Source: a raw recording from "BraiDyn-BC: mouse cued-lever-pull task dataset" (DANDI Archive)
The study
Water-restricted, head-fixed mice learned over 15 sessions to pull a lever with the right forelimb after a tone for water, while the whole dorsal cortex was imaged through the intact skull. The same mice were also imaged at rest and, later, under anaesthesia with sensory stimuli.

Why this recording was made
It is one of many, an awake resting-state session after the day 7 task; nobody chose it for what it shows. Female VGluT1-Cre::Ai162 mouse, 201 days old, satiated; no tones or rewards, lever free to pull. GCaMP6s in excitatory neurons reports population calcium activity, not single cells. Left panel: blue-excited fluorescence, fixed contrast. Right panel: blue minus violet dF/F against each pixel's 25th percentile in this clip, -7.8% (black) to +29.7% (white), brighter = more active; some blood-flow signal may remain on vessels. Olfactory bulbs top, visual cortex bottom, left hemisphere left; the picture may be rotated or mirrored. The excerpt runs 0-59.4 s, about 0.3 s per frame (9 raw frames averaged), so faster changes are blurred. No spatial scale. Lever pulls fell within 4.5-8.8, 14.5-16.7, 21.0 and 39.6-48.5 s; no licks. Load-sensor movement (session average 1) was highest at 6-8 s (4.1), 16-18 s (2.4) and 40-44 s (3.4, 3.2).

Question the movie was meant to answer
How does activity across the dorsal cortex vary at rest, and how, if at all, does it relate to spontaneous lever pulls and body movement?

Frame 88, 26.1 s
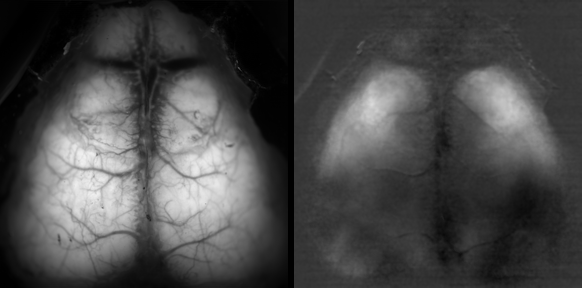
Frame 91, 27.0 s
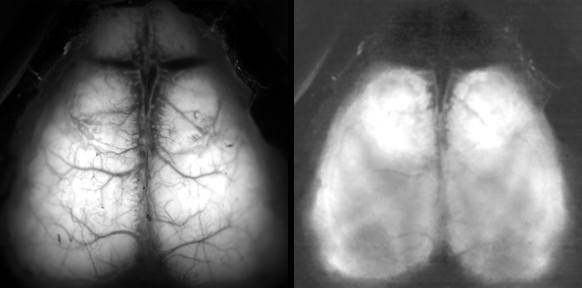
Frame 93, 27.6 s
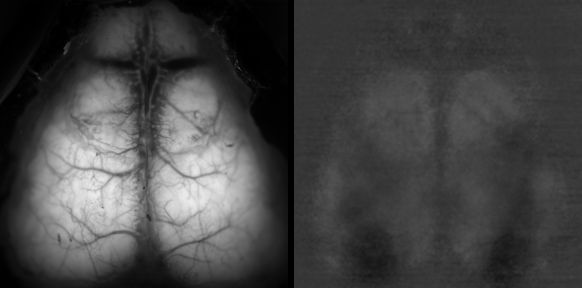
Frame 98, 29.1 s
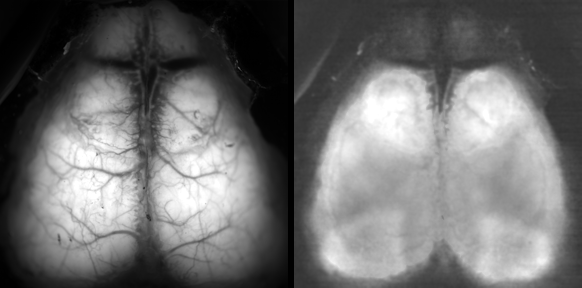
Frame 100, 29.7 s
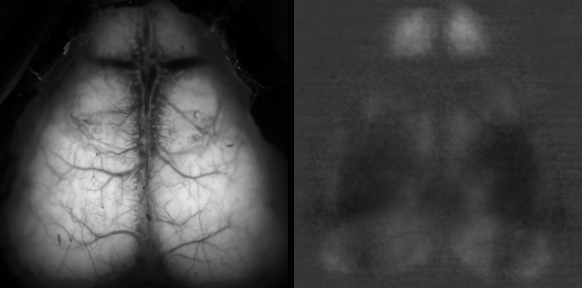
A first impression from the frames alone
Three very large, half-second global activations in a nearly still animal. Frames: nearly all dorsal cortex brightens at 27.0, 29.1 and 33.3 s and is near or below baseline about 0.6 s later, with no pull and low body movement. The strongest zone moves from frontal motor cortex (first two) to the posterolateral visual borders (third), while the olfactory bulbs do not brighten at the peaks. The raw fluorescence panel changes in the same direction. Established: large, brief, widespread events occur as abnormal synchrony in some other GCaMP6 lines (PMC5604087). Inference: the changing hot spot suggests either several starting sites or a shared drive meeting different local excitability. Arousal events or unrecorded facial movement remain possible.

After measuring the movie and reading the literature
Half-second flashes across the cortex of still mice
In two of three awake mice looked at in a public brain-imaging dataset, most or all of the top of the cortex at times flashes bright for about half a second, a pattern that resembles one the dataset paper says its animals do not show, though drowsiness would explain it as well as abnormal synchrony.

What causes these flashes is untested: no field potential, pupil or face video, or 30 Hz data was available, and the authors' own check (Fig. S2) could not be seen.

What is seen is solid. While the mouse was fairly still between bouts of lever pulling, essentially its whole dorsal cortex brightened by 20-21% at 27.0, 29.1 and 33.3 s, for about half a second, in both hemispheres, then dipped to 4.5-6.6% below baseline. Movement bouts in the same clip reach about 12% and last seconds. Uncorrected fluorescence rises 18-20%, the olfactory bulbs and border hardly change, and the image is stable, so lamp, motion and blood flow do not explain the events. The 0.3 s averaging may widen and shrink briefer events but would not create them.

The same measure finds short, large events in 3 of 6 movies, from 2 of 3 awake mice: 3 here, 14 in resting mouse #122 and 3 in this mouse on task day 1. Only 12 of the 20 are near-global; the rest are mainly frontal. Three movies have none. Injection tests show the detector misses about half of large events in two of those, but no frame in any of the three reaches main-movie height.

The nearest known result is interictal-like flashes in some GCaMP6 lines, and the dataset paper states that its animals show no such activity. These clips sit awkwardly with that sentence but do not refute it, because its criterion is unknown. Several measurements go against the epileptic reading: the maps are not stereotyped (pairwise r from -0.53 to 0.96), some are strongest posteriorly, the rate in this mouse (3 per 59 s) is below the published range, and a threshold scaled to each clip's variability keeps 2 of the 20.

Low-arousal synchrony fits about as well. Events favour stillness (pooled p = 0.004; per movie 0.10, 0.03, 0.15), though missed detections during movement could contribute, and one task event coincides with a pull and lick. Head-fixed mice often doze unnoticed. The bulb rise seen after two main events is not general. I put low-arousal bursts at 45%, interictal-like events at 40%, unseen twitches or arousals at 12%, artefact at 3%.

The first reader's several-starting-sites inference is unsupported, since onsets cannot be read at this frame rate. What remains new is a resemblance in a cross missing from the published table, in two mice. The public 30 Hz data with face and eye video would test arousal; only field potentials could call the events epileptiform.

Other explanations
1. Interictal-like events linked to the transgene cross (about 40%). FOR: short, large cluster on the prominence-width plot used as the diagnostic in PMC5604087, mostly bilateral, >10% dF/F; 14 events/59 s in #122 and 3/59 s in each #130 clip against a reported 0.1-0.5/s, so #130 is below that range; shortest interval 1.2 s against a reported refractory 0.5-1 s. Strongly frontal maps (front at least 1.5 times back) in 9 of 14 events in #122, 2 of 3 in task day 1 and 1 of 3 in the main movie fit the published antero-lateral focus. AGAINST: published events are stereotyped within a recording and usually weak in visual cortex; these are not stereotyped and several are strong posteriorly. A variability-scaled threshold (prominence >5 robust SD of the clip) keeps only 1 of 3 main events, 1 of 14 in #122 and 0 of 3 in task day 1, so the fixed-threshold cluster is less extreme than it looks.
2. Brief arousal, twitch or face movement hidden by 2 s load averages (about 12%). FOR: bulb rise after 2 of 3 main events, and bulb signal tracks movement (r 0.53-0.71); one task event at a pull and lick. AGAINST: no extra bulb rise after events in #122; movement bouts in the main clip give slower, posterior, half-size activity with bright bulbs.
3. Optical or blood-flow artefact (about 3%): contradicted by bulbs, border, alignment and raw fluorescence; the violet channel was inferred, not viewed.
4. Upper tail of ordinary bilateral activity: overlaps the leading reading. The intermediate event at 58.2 s and the scaled-threshold result speak for it; the gap on the fixed prominence-width plot speaks against it.

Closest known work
Nearest, opened: PMC5604087: interictal-like widefield flashes in GCaMP6 lines. Same: brief, >10% dF/F, usually bilateral, short-large cluster. Different: stereotyped, antero-lateral, LFP-backed; Slc17a7-Cre tested with Camk2a-tTA;Ai93 (1/5) and Ai95 (0/7); Ai162 not in its tables. What is left as new: similar-looking events in 2 of 3 awake VGluT1-Cre::Ai162 mice, with varying maps, of unknown cause.
PMC12307678 (opened): this dataset, reports absence.
PMC7758068 (passages): head-fixed mice often fall asleep and bilateral correlations grow; not calcium flashes.
PMC6510533 (passages): symmetric bilateral ongoing activity in awake mice; no near-global half-second flashes in the passages read.
PMC5550430 (passages): drug-induced focal interictal events in visual cortex.
PMC11136495 (passages): uses CaMKII-Cre x Ai162; no match for epileptiform or aberrant.
PMC7324787: no match for epileptiform, aberrant or Ai162.
PMC6086366 (recalled as the Ai162 line paper): not in the open collection, unchecked.
PMC13746218: only 1,987 characters available, uninformative.

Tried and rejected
Lamp flicker, motion, duplicate frames, saturation and violet contamination as causes. Stereotyped single focus: rejected by maps. Bulb rise as a general follower of events: not supported in #122. Onset order: unresolvable at 0.3 s.
Positive control: injected 20% transients were recovered 96% (#60), 44% (#130 task day 7) and 52% (anaesthetised) in the three negative movies, so detector zeros are strong only for #60. Independently of the detector, no frame in these movies has a mean above 13.4, 12.8 or 15.2%, so isolated flashes of main-movie height (about 20%) are absent; smaller ones could be missed.
Variability-scaled threshold: does not preserve the cluster. Literature searches found no direct report.

